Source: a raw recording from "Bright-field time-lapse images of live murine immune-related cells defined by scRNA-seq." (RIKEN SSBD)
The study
Single live mouse cells were filmed in bright field, then isolated by an automated cell picker and profiled by single-cell RNA sequencing, which gave each cell its type. One set covers three cell lines (T cell, leukemia, hematopoietic progenitor); another covers primary blood CD4+ T, CD8+ T and B cells.

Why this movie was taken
It is one of many recordings collected to pair label-free images of single cells with a sequencing-defined type; it was not chosen for a particular event. This cell was assigned to the T cell line; the three lines were probably imaged as a mixture (inferred from the file name). No treatment or control is recorded; medium, temperature and substrate are unknown. Greyscale transmitted light, 20x objective, one focal plane: brightness is optical contrast and depends on focus, not a reporter. 30 frames, 1 min apart, 0 to 29 min. The field is a 32 x 32 µm crop, enlarged 4x (0.08 µm per pixel as shown; original 0.32 µm), with fixed contrast and no frames dropped or averaged. The crop appears re-centred on the cell in each frame, so travel across the dish cannot be read.

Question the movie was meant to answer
What do the outline, size and internal texture of this cell look like over 29 min, and do they change?

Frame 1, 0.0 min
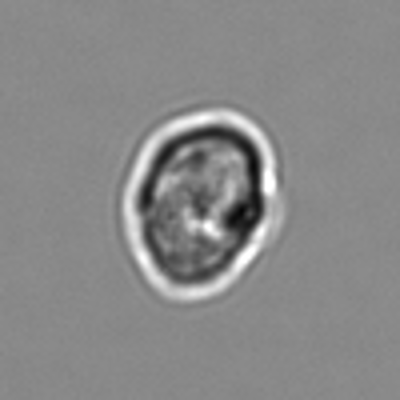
This is a single living cell from a mouse T cell line, a lymphocyte grown in culture. Such cells typically have a large nucleus that leaves a thin shell of cytoplasm for mitochondria, vesicles and the centrosome. Beneath the plasma membrane, an actomyosin cortex holds the cell rounded under tension. Where that cortex weakens or actin polymerises locally, the surface can push out as a bleb or ruffle. Migrating T cells extend an actin-rich front and carry the centrosome and most microtubules behind the nucleus, in a rear uropod (PMC2808253). The recording asks how much of this shows without labels over half an hour, so that shape and texture can be paired with the cell's transcriptome.

At the start the cell is intact and refractile, with a continuous sharp boundary that argues against lysis. It is a mild oval, roughly 10 by 13 µm, so cortical tension is not rounding it into a perfect sphere. One flank carries a faint, low-contrast bulge outside the main outline, probably a thin protrusion or small bleb. Just inside lies a compact dark body, with a bright patch nearer the cell centre; these may be vesicles, lipid droplets or clustered organelles, though focus alone can set their brightness. No nuclear envelope or condensed chromosomes can be identified, so cell-cycle stage remains open.

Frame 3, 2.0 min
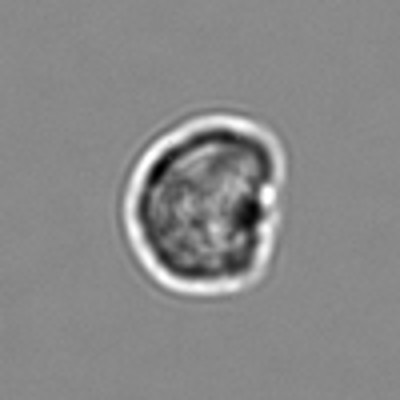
The T cell is actively remodelling its cortex along one flank, so the surface is reshaped within a minute. The faint bulge seen at the start is gone from its first position by 1 min, when a different low-contrast lobe fills a gap in the outline further along the same side. By 2 min that gap has closed, and the flank is flattened with a small notch. This turnover fits short-lived blebs or ruffles: probably the membrane swells where the cortex is weak or actin polymerises, then actomyosin rebuilds and pulls it in. One-minute sampling cannot separate the two, and rolling of the cell could shift the lobe as well.

The cell also shortens by roughly 1 µm and becomes less oval, while the rest of its boundary stays smooth and intact. The dark body blurs and then sharpens beside the notch, and the central bright patch breaks up, so organelles are moving or passing through focus. The dark body's recurrence at the active flank hints at polarity but does not establish it.

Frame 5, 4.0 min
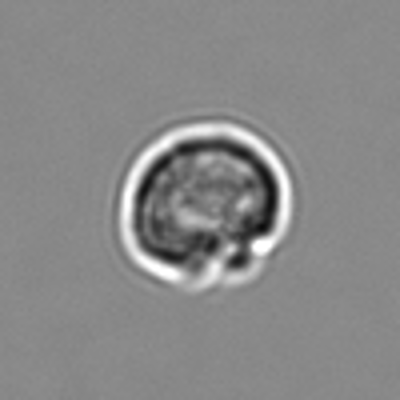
The T cell is concentrating its surface activity in one sector while the rest of its cortex stays smooth and rounds up, a stronger sign of polarity than before. At 3 min the flank next to the notch bulges into a broad lobe, with a dark streak running inward from the notch. By 4 min two small lobes sit side by side with a bright cleft between them. Probably the cortex yields or actin pushes out at neighbouring spots, and contraction or membrane folding deepens the groove between them. Whether this sector is a leading edge or a rear cannot be told without the cell's path.

The notch has also shifted by roughly 45° around the outline, mostly in the last minute. The interior pattern turns the same way, by about 20° up to 3 min and less certainly by 30° or more up to 4 min. The whole cell is therefore probably rolling and carrying the active zone with it, rather than the zone travelling along a still cortex. The dark body now looks less like a single organelle: dark patches flank the cleft, so at least part of that contrast probably comes from the folded surface.

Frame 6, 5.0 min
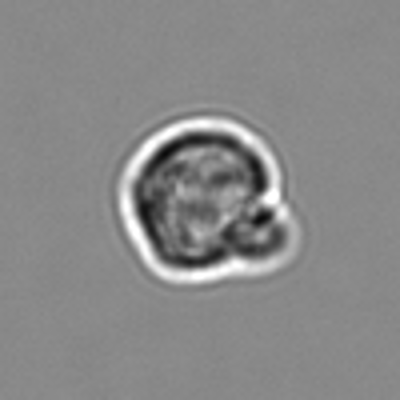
The T cell has turned its scattered surface activity into one larger protrusion. The two small lobes and the cleft between them have given way, within a minute, to a single lobe roughly 4 to 5 µm across, with an indentation on each side where it joins the body. They probably merged, or one retracted as the other expanded. The lobe now has internal texture and a very dark spot near its neck, so cytoplasm and perhaps organelles have probably flowed in, as expected if cortical contraction pushes fluid through a weak sector. Its fainter rim suggests it is thinner or lies at a different height from the body.

The indentations may reflect a contractile collar, or simply the edge of the stiffer cortex. This fits a large bleb or pseudopod, but a uropod remains possible. The rest of the outline stays smooth and continuous, which argues against generalised apoptotic blebbing. The active sector has swung back by roughly 40°, reversing its drift of the previous two minutes, and the interior pattern turns the same way by about 30°. The whole cell has therefore probably rocked back, carrying the site with it.

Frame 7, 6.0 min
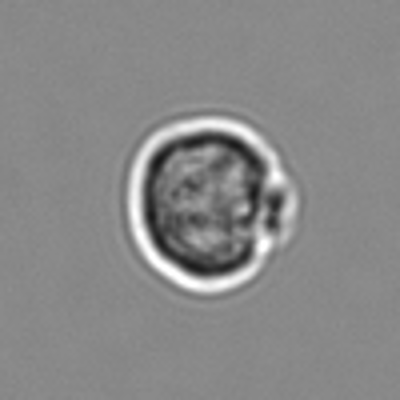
The T cell has pulled most of its large lobe back within a minute, leaving a shallow cap about 2 µm high that spreads over roughly 6 µm of the same active flank. Cortical actomyosin has probably re-formed beneath the lobe's membrane and contracted, returning cytoplasm to the body; a lobe tipping out of the focal plane could look similar.

A dark edge now runs most of the way across the cap's base, separated from it by a pale strip, where the earlier lobe seemed open to the body. In Dictyostelium blebs, the old cortex stays at the base as an actin scar before it disintegrates (PMC9037949), and this edge could be such a layer, though a fold or overlapping surfaces would also fit. Two dark spots in the cap may be organelles or wrinkled membrane. The fast reversal weakens the idea of a stable uropod. The active sector has moved about 20° further in the direction of the last minute's swing, and the interior pattern probably turns with it, so rolling likely contributes, while the opposite cortex stays smooth.

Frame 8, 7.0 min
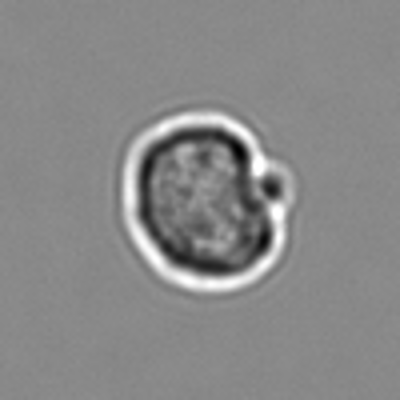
The T cell is narrowing its protrusion and taking part of that flank back into the main body. The cap's base shrinks from about 6 to 4 µm, leaving a small rounded knob seated in an indentation. The shoulder on one side, where the cap had spread, swells outward and now carries the same thick, smooth rim as the rest of the cell. Probably cortex has re-formed there and cytoplasm has shifted into it, while a smaller patch of membrane stays lifted; rolling could also bring a fuller part of the body into view.

The dark edge still crosses beneath the knob and now curves inward, so the boundary has lasted at least a minute. That fits a residual cortex or a fold better than chance overlap. The cap's two dark spots have given way to one central spot, which may simply be light focused by a small round lobe, weakening the organelle reading. Elsewhere the outline stays intact.

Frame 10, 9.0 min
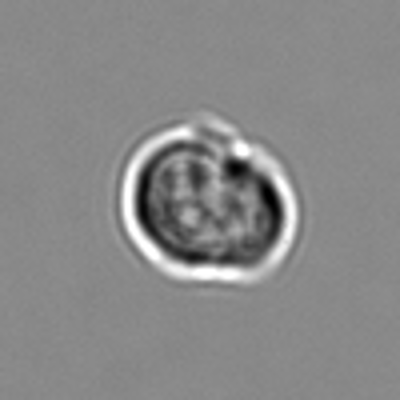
The T cell takes its knob back into the body and then opens a new active site, continuing its cycle of membrane expansion and cortical recapture. By 8 min the knob has become a blunt corner and the dark edge no longer crosses its base, so the residual-cortex or fold boundary has cleared or moved out of focus. The dark spot now lies just inside the corner and may be infolded membrane or trapped organelles.

At the same time the cell turns angular, and a sharp notch appears on the opposite flank. Uneven actomyosin tension probably draws in several cortical sites, so activity is not confined to one sector as earlier notes suggested. By 9 min that notch is gone, while a faint, streaked lobe about 4 µm wide sits beside a new cleft, some 70° from the former knob. A shallow dent on the opposite side is offset by about 55° from the lost notch, and a dark patch now sits under the cleft, about 60° from the corner's. A roll of about 60° could explain these shifts, but the interior pattern, including the central bright patch, turns by no more than about 10°. Fresh local contractions are therefore likelier.

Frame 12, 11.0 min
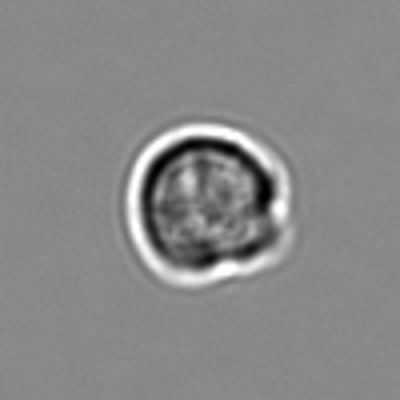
The T cell is squeezing one flank into a broad protrusion and then drawing most of it back within about two minutes. By 10 min the faint lobe of 9 min has gone, but the cleft beside it persists in nearly the same place. With the deepened dent across the cell, it sets off a textured lobe reaching about 5 µm beyond a wide waist. Cytoplasm probably fills this lobe freely, while paired contractile or stiffer cortical zones hold its neck.

By 11 min the cleft has moved roughly 65–70° around the outline toward the dent, which has barely shifted. The sector between them has shrunk to a low corner with a faint rim, and the main body has become rounder, as if it has taken the contents back. This unequal movement argues against simple in-plane rotation and favours local cortical remodelling, although tilting remains possible. The waist superficially resembles a cleavage furrow, but its unequal halves and rapid reversal argue against division.

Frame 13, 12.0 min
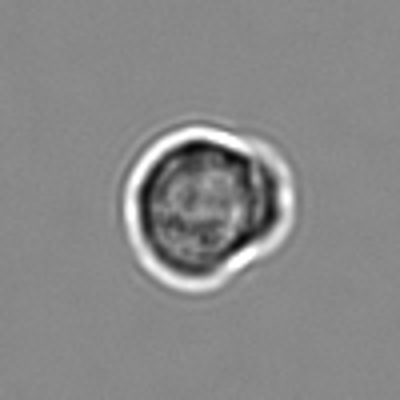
The T cell re-expands its active flank as one smooth cap, about 3 µm high and 7 µm wide, spanning the cleft and low corner seen a minute earlier. Probably the membrane there yielded again, and fluid cytoplasm filled it while the stiffer cortex held the base.

A dark, partly doubled line with a pale strip beside it again crosses the base from shoulder to shoulder, as at 6 to 7 min. Its return with a new cap supports a boundary tied to protrusion, such as residual cortex beneath lifted membrane, although a membrane fold or the cap overlapping the body remains possible. Little granular texture shows beyond the line, so larger organelles may be held back.

The dent beside the cap has broadened and shifted about 20° toward it, and the body's opposite shoulder has flattened, consistent with cortical tension on both sides of the neck. The central texture has also rearranged, so tilting could contribute.

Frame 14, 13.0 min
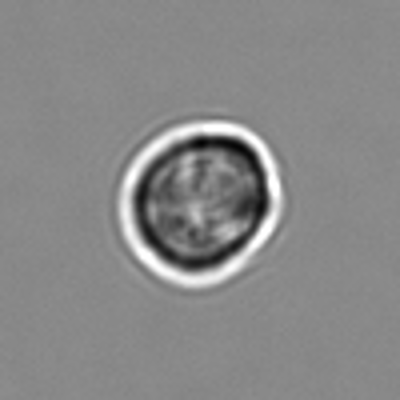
The T cell absorbs its cap into the main body within a minute, ending another expansion-and-recapture cycle. Its overall length falls by only about half a micrometre, while the body fills out: the flattened shoulder swells into a smooth curve, and the dent on the other side relaxes to a nearly straight edge. This looks less like a lobe simply hauled inward than cytoplasm being redistributed as the neck opens. Probably new cortex formed under the cap's membrane while the stiffer base was dismantled or relaxed, so tension rounded the whole cell.

The dark line across the base has vanished with the cap, as it did around 8 min. That repeated pairing argues against a permanent structure such as the nuclear edge, but does not separate residual cortex from a fold. A blunt corner with a dark patch just inside remains, also as at 8 min, perhaps infolded membrane or gathered organelles. The interior texture is rearranged, so tilting could have hidden part of the cap.

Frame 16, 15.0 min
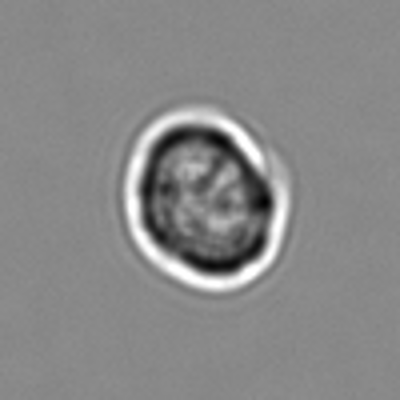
The T cell opens a low lobe beside its blunt corner, then pulls in most of that flank within a minute and squeezes itself into an oval. At 14 min the lobe bulges with a faint rim and internal texture, next to a small notch, while the rest of the outline is nearly circular. By 15 min a straight, sharply edged flank has replaced most of the lobe, leaving only a thin, low-contrast crescent outside the corner. Probably new cortex formed and contracted, although tilting could hide part of the lobe.

The opposite flank also flattens, with a shallow dent, as the cell lengthens by just over 1 µm. Tension across the cell probably displaces cytoplasm toward both ends, so contraction reaches beyond the protrusion site.

The dark patch swells and then compacts but stays at the corner, and the interior pattern, though it shifts in detail, still matches best with no turn between 14 and 15 min. That argues against in-plane rotation here and ties the patch to this cortical site, either as infolded membrane or as organelles held there.

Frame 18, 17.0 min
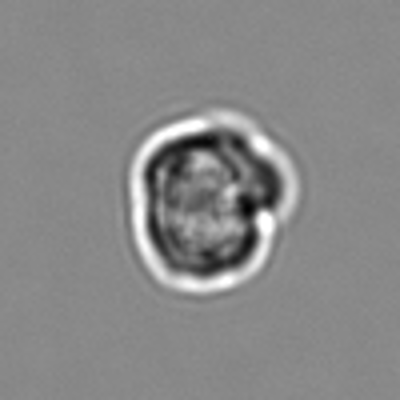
The T cell first seals its active flank, then opens a large new protrusion there within a minute. By 16 min the thin crescent is gone and the outline is a smooth oval, so the cortex was probably briefly continuous all round. By 17 min a cap roughly 9 µm wide and 3–4 µm high has swelled out, divided by a shallow dip into two unequal lobes and ending in a deep notch. The membrane probably yielded at neighbouring spots, although some tilting cannot be excluded. The opposite flank now has a shallow dent, consistent with tension across the cell driving cytoplasm outward.

A dark line with a pale strip beside it again follows the cap's base, but only about halfway from one shoulder. This third pairing strengthens the link to protrusion; the gap could be where a residual cortex is open, or where a fold leaves focus.

The dark patch spreads along the flank at 16 min, then compacts inside the notch. It stays near its old position while the membrane moves out, which favours infolded membrane or organelles held at the neck.

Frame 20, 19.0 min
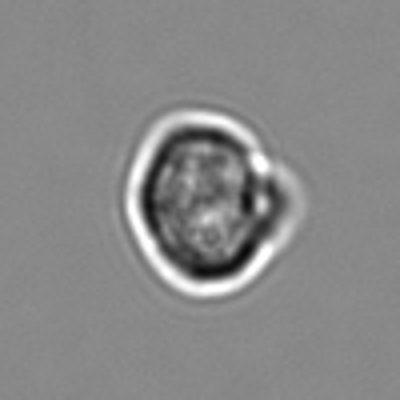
The T cell pulls in most of its two-lobed cap by 18 min, then pushes a single new lobe out of the same flank by 19 min. The retracting cell turns angular with straight sides, as at 8 min, probably because cortical tension is acting at several sites. It then becomes a smooth egg shape, and the dent on the opposite flank fills out.

Recapture is uneven. The smaller lobe merges into the thick-rimmed body, and the dip that divided the cap persists and sharpens into one shoulder of the new lobe. The old deep notch disappears under that lobe, roughly 7 µm wide and 3 µm high, with a faint rim. The cell has therefore probably rebuilt cortex on one side while the weak zone extended past the notch on the other, although tilting could contribute.

The dark patch remains near its old position, now as a short bar across the lobe's base with a bright spot beyond it. It may thus be part of the recurring base boundary, making residual cortex or a fold somewhat likelier than organelles.

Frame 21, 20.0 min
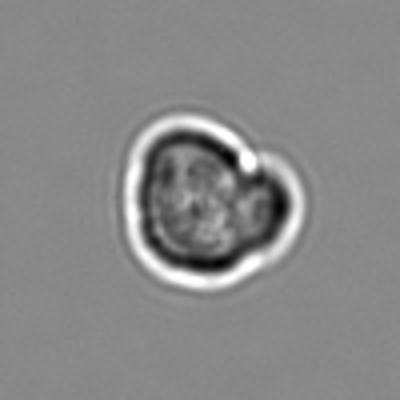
The T cell fills out its lobe and opens it to the main body, turning a shallow cap into a rounded protrusion about 4 µm high. The dark bar and bright spot at the base are gone, and grainy texture now runs from body to lobe, so cytoplasm and perhaps small organelles have probably moved in. The lobe's rim has also thickened over most of its arc, staying faint only beside the notch. New cortex has probably formed under the membrane while the old layer at the base broke down, although a lobe settling into focus would look similar.

Here the base boundary disappears while the protrusion persists, so it need not vanish only as a lobe is absorbed. That fits a residual cortex being dismantled, though a fold could smooth out the same way.

The notch has cut inward by about 1 µm and the opposite shoulder has become concave, while the body shortens slightly across the lobe's axis. Tension at the neck probably helps drive contents into the lobe.

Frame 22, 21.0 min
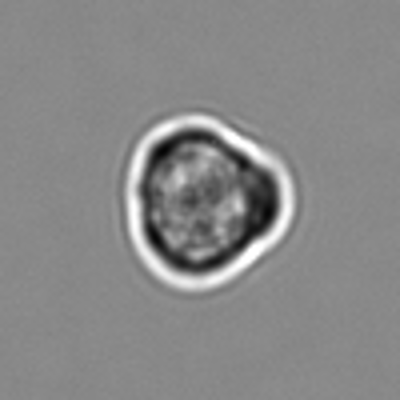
The T cell is recapturing its lobe with a cortex that now looks continuous around the whole outline. The lobe drops from about 4 to 2.5 µm high, and its rim becomes as thick and bright as the body's, including beside the former notch. That notch opens within the minute into a shallow, almost straight flank, and the opposite concave shoulder also eases. New cortex under the lobe has probably begun to contract while tension at the neck relaxes, so contents return to the body.

The grainy texture that ran into the lobe now stops near its base, leaving a mostly dark zone beyond. Larger contents have probably been drawn back, although the dark band inside any steep cell edge, or a tilt, could hide them. No distinct base line with a pale strip returns, so recapture can proceed without that boundary being visible. The remaining granular area is rounded and has several dark spots; it may include the nucleus, but no envelope can be traced.

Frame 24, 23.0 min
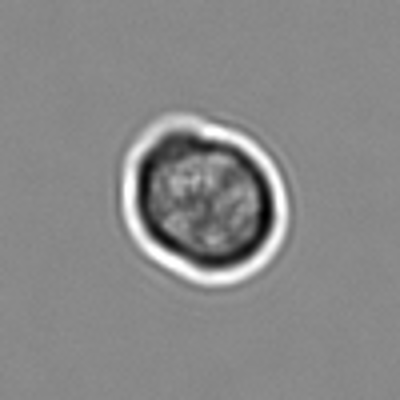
The T cell first merges its lobe with the body, then opens a new weak site on another part of its cortex. By 22 min the lobe's shoulder opposite the former notch has swollen outward by nearly 1 µm and granular texture fills the former lobe, yet the cell's width along the lobe's axis hardly changes. That side of the neck has therefore probably relaxed, letting larger contents move outward rather than the lobe being hauled in. The shallow indentation at the former notch persists.

By 23 min that indentation has filled out and a low, faint-rimmed bulge, about 5–6 µm wide and 1–1.5 µm high, appears beyond a sharp new shoulder, over 100° from the old lobe. The bright interior patch near it keeps roughly its place, which argues against the whole cell rotating that far, though tilting remains possible. The bulge is dark and nearly free of granules, so probably mostly fluid cytoplasm has entered. A short dark edge runs in from its shoulder, without a clear pale strip. The opposite flank flattens, again consistent with tension across the cell.

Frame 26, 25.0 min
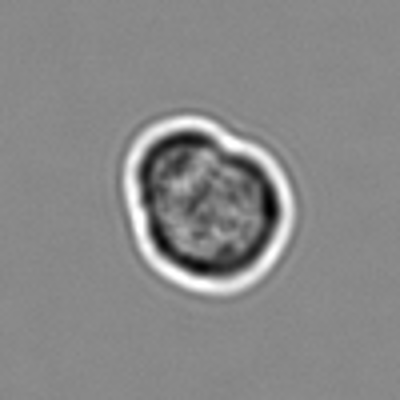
The T cell builds its faint bulge into a broad, body-filled lobe and then narrows the base behind it. By 24 min the bulge has a thick, bright rim and granular texture close to its tip, making the cell pear-shaped and roughly 0.5 µm longer. Cortex has probably formed beneath the membrane while cytoplasm and larger contents moved in, although a change in focus could thicken the rim.

Over that minute the shoulder notch, the opposite dent and the interior pattern all shift about 25° in the same direction. The whole cell has therefore probably turned as one body.

By 25 min that agreement breaks down: the notch stays nearly in place, while the dent moves another 15–20° toward the lobe and sharpens. This favours local contraction, with the two indentations flanking a wide waist. The lobe becomes blunter and contains a dark patch, possibly clustered organelles. No base line with a pale strip appears, so contents seem free to pass.

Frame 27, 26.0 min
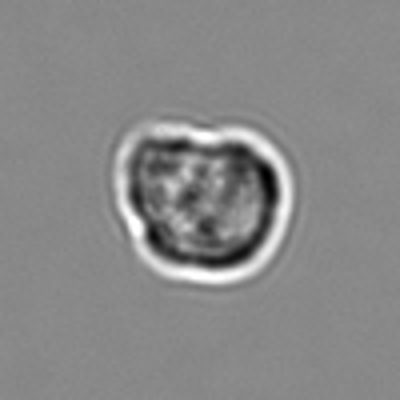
The T cell keeps its lobe and turns as a whole, while the cortex at the lobe's outer corner probably begins to yield again. The notch and dent flanking the lobe both shift about 15–20° in the same direction and stay roughly 110° apart, and the lobe's dark patch follows by a similar but smaller angle. That shared movement fits rolling better than separate cortical contractions, unlike the previous minute.

The dent cuts in more sharply, and the notch becomes a saddle between two shoulders, but the waist between them stays about 9 µm wide. The indentations are therefore not closing a neck, and granular contents still run freely into the lobe.

The lobe's tip has become squarer and its rim paler and more diffuse, much like earlier low-contrast bulges. The membrane there may be thinning or lifting from its cortex, although tilt could also fade the rim. Interior patches look more contrasted, so either organelles have rearranged or turning has brought different contents into focus.

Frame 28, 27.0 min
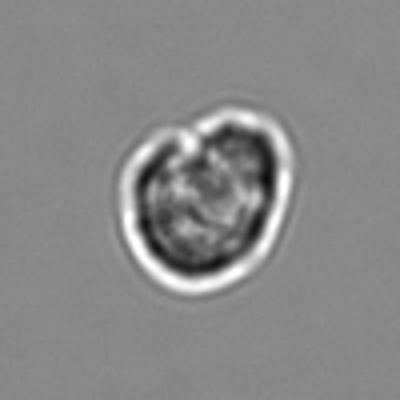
The T cell replaces its two shallow indentations with one deep cleft and a large lobe beside it. The cleft cuts in by roughly 2 µm, while the lobe, about 8 µm wide, carries a thick rim and textured contents. Cortex therefore probably lines it already, with cytoplasm passing freely through its broad base.

Two routes could produce this. The saddle may have contracted sharply almost in place, driving contents into its far shoulder while the old lobe and the dent beyond it were absorbed. Alternatively, the cell rolled by about 90°, bringing the old dent and lobe round together. The interior is too rearranged to decide, and such a turn would be faster than those inferred before. Either way, the faded outer corner did not open into a distinct bleb, so my suggestion of yielding there gains no support.

Pale streaks run inward from the cleft along the lobe's base, perhaps a membrane fold. Near the cell centre, a smoother rounded area partly edged by a dark curve may be part of the nucleus, but this is uncertain.

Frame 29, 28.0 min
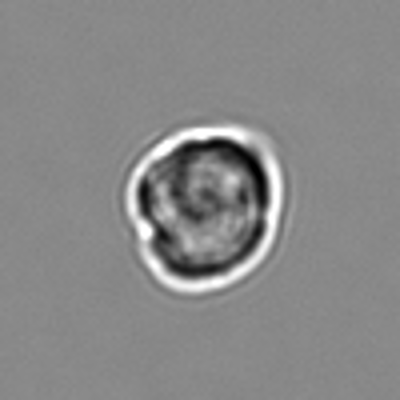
The T cell recaptures its lobe and closes the deep cleft within a minute, rounding up again. Its long axis shortens by roughly 1.5 µm and the waist disappears, so cortical tension has probably drawn contents back into the body as the cleft relaxed. The lobe already seemed lined by cortex at 27 min, which would make rapid contraction possible. The area inside the outline also falls by about 14%, the largest one-minute drop of the recording. If volume is kept, the cell has become taller or tipped on end, although the dimmer rim means a focus change could contribute.

A smaller notch, under 1 µm deep, now indents the outline about 95° from the old cleft. It could be that cleft carried round by rolling, but no matching large lobe sits beside it, so rolling alone cannot explain the change. Loss of one contraction site and appearance of another seems likelier, although tilting remains possible.

On the former lobe's side, a short stretch of rim turns pale and diffuse, perhaps membrane starting to lift; a similar fading at 26 min opened no distinct bleb. The rounded central area recurs, edged by dark patches and with a dark spot inside, making a nucleus slightly more plausible but still unproven.

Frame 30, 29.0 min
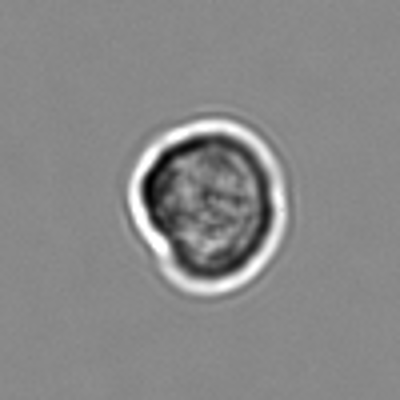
The T cell ends the recording with an apparently continuous cortex and only a shallow indentation, between protrusions rather than in one. The rim that had paled at 28 min is thick and sharp again, so membrane there either resealed onto its cortex or had only tilted. As at 26 min, fading did not lead to a bleb, so it is a poor predictor of one.

The notch broadens into a slanted saddle and shifts about 20° around the outline, while a faint dent across the cell shifts roughly 15° in the same direction. A modest roll probably explains this better than two new contractions. The cell's length and area hardly change, so it does not regain the extent it lost a minute earlier.

The rounded central area breaks into fine streaks, weakening its reading as a nucleus. Over 29 min, the cell repeatedly expands and recaptures its surface without visible division, lysis or lasting polarity, consistent with a living cell with a dynamic cortex; the molecular driver remains unseen.

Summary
A lymphocyte's shape reflects a balance between cytoplasmic pressure and its contractile actomyosin cortex. This T cell probably lets membrane expand where the cortex yields or actin pushes outward, then rebuilds and contracts the cortex there. It starts as a mild oval with a faint bulge (0 min), then forms a 4–5 µm lobe at 5 min, reduces it to a knob by 7 min and absorbs it by 8 min. Further protrusions appear at 9, 10, 12, 14, 17 and 19–20 min, mostly on the same flank, and many shrink or merge within one to two minutes. At 23 min a new bulge opens over 100° from the previous lobe and fills with textured contents by 24 min. A deep cleft and broad lobe follow at 27 min and largely resolve by 28 min. The cell ends rounded, with a shallow saddle. Rolling probably moves the active sector at 2–7 min, when it drifts about 45° and then swings back with the interior pattern turning alongside, and again at 24 and 26 min. At 9 min, and from 14 to 15 and 17 to 18 min, the outline changes while the interior hardly turns. Together with contents that appear or clear within lobes, this favours real remodelling.

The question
The movie answers this partly. The outline clearly changes: it is oval at 0 min, knobbed at 7 min, flattened with a thin crescent at 15 min, bulging at 23 min and rounded with a saddle at 29 min. Size changes little overall: the body stays roughly 10–13 µm across, with length changes of about 0.5–1.5 µm. The area inside the outline varies by only a few percent around its mean, with no sustained growth or shrinkage, apart from a drop of about 14% between 27 and 28 min. Volume cannot be measured from one focal plane. Internal texture also changes, with dark and bright patches repeatedly rearranging, but movement of organelles cannot be separated from out-of-plane rolling or focus. Nucleus and cell-cycle stage remain unidentified. Two other recorded cells of this line, and one hematopoietic progenitor, also reshape and protrude, so this behaviour alone does not mark the T cell line.

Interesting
1. A dark line with a pale strip crosses the protrusion base at 6–7, 12 and 17 min, and a short bar recurs at 19 min. It may be residual cortex beneath lifted membrane, like the actin scar of Dictyostelium blebs (PMC9037949). Confidence is low to moderate, since a fold fits too. Fast confocal imaging of membrane and F-actin reporters would distinguish them.

2. Dents often form across the cell from a protrusion or flank its neck (10, 15, 17 and 20 min), suggesting that contraction helps drive contents outward. The association is moderately certain, causation is not. Myosin-II imaging, blebbistatin and local laser ablation of the cortex could test it.

3. Protrusions recur on one flank for much of the first 22 min, then a distant site opens at 23 min. The cortex may hold a temporary weak zone with short-lived polarity: at 2–7 min the zone seems to turn with the cell, as expected if it is fixed in the cortex. Confidence is low because rolling blurs position later. Tracking a centrosome marker and ERM proteins in three dimensions, with an inert surface bead to report rotation, would test this.

